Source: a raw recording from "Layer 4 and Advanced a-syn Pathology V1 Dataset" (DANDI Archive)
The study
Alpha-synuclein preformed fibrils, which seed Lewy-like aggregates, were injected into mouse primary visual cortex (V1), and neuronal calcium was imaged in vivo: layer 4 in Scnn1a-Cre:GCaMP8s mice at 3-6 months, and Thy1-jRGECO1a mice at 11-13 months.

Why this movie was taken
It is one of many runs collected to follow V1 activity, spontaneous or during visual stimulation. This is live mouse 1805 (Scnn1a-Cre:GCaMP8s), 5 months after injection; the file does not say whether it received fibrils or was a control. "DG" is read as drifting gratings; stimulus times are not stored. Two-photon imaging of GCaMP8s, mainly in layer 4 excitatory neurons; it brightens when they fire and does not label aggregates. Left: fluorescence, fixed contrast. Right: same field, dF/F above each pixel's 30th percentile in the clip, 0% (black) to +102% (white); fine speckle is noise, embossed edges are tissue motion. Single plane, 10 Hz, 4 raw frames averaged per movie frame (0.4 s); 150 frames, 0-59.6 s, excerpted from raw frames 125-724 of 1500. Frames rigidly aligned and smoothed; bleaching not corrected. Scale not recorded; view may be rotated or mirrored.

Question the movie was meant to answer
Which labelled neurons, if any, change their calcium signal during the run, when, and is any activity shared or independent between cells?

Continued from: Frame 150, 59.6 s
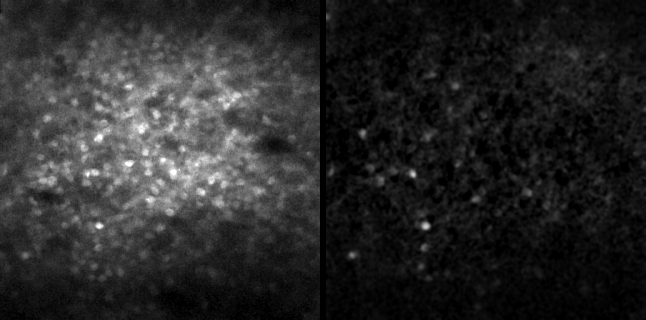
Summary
Layer 4 excitatory neurons receive thalamic and local input. Spiking opens calcium channels, and GCaMP8s brightens until calcium is cleared. Here a small, changing set of neurons fires against fluctuating neuropil, and several of them return. A dozen or so scattered somata are active at 0.0 s. One upper-edge neuron is strongly elevated from about 6 to 16 s. A mid-left neuron saturates at 6.0-8.4 s, falls quiet, and bursts again from 15.2 s to about 21 s, as scattered cells join at 16-18 s. A neuron at the dim lower border fires at 16.8 s and again at 23-28, 29.6 and 35-40 s; a small central one fires near 23, 25, 30, 46 and 50.5 s. Diffuse rises peak at 6.4, 15.2, 18.8-19.2, 22.4, 26.8, 30.4, 34.4, 42.4, 48.0, 55.6 and 59.6 s, with deep dips at 1.2, 28.8 and 40.8 s. Groups of somata start together at 18.8 and 25.2 s, then part. Fluorescence sinks by about 20% over the clip, even in the vessel-like gaps, so bleaching or drift probably makes the later part look quieter. Shared input could drive the cycles, but tissue movement and focal shifts also contribute.

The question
The movie answers most of this. Individual neurons clearly change, at known times: the mid-left burster (6 and 15 s), the lower-border neuron (16.8, 23-28, 35-40 s), the upper-edge neuron (6-16 s) and a different border neuron from 57.2 s. Activity is mainly independent but not wholly so. Onsets and durations differ even between touching cells (10-15 s), and after local and field-wide neuropil are removed the mean correlation between 130 somata is only about 0.05. That is still above the roughly 0.005 expected from time-shuffled traces, and 14 somata start within 0.8 s at both 18.8 and 25.2 s, when shuffling rarely gives more than 10. Neuropil is far more shared, with a mean correlation near 0.75 between places. In layer 2/3 of mouse V1, too, neuropil is much more correlated than cell pairs [PMC5519560]. Residual motion and overlapping neuropil may inflate the somatic figures. Stimulus times are missing, and a spontaneous run from the same mouse a month earlier shows field swings nearly as large (about 5% against 6%), so gratings are not needed to explain them. The movie cannot show a fibril effect, since treatment is unknown and aggregates are unlabelled.

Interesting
First, neuropil and strong somatic firing are only loosely tied. Some diffuse peaks recruit a group of cells (18.8 s), while others bring no strong burst (55.6 and 59.6 s), and a neuron can fire while the neuropil is empty (29.6 s). Axons arriving from elsewhere, or subthreshold dendritic input, could supply the diffuse signal. I am fairly sure of the mismatch but not its cause. A calcium-independent reference channel and axon-only GCaMP would test it.

Second, the same neurons return. About a quarter of the followed somata have two or more separate episodes, and some plateaus last seconds, far longer than one transient. Repeated grating responses, a favoured local subnetwork, an internal state or hyperexcitability could explain this. In another seeding model, striatal fibril injection raised spontaneous activity in layer 2/3 somatosensory neurons [PMC8643497], but nothing here shows that cause. I am sure of the recurrence and unsure of its meaning. Stimulus timestamps, running and pupil records, and cell-attached recording with control animals would separate these.

Third, one soma near the centre is among the brightest in the field throughout, with little dF/F. High expression, raised resting calcium or tonic firing hidden in the baseline could explain it. I am confident of the brightness only. A calcium-insensitive co-label, lifetime imaging of a suitable calcium sensor and post-mortem phospho-synuclein staining could distinguish these and test any link to aggregates.

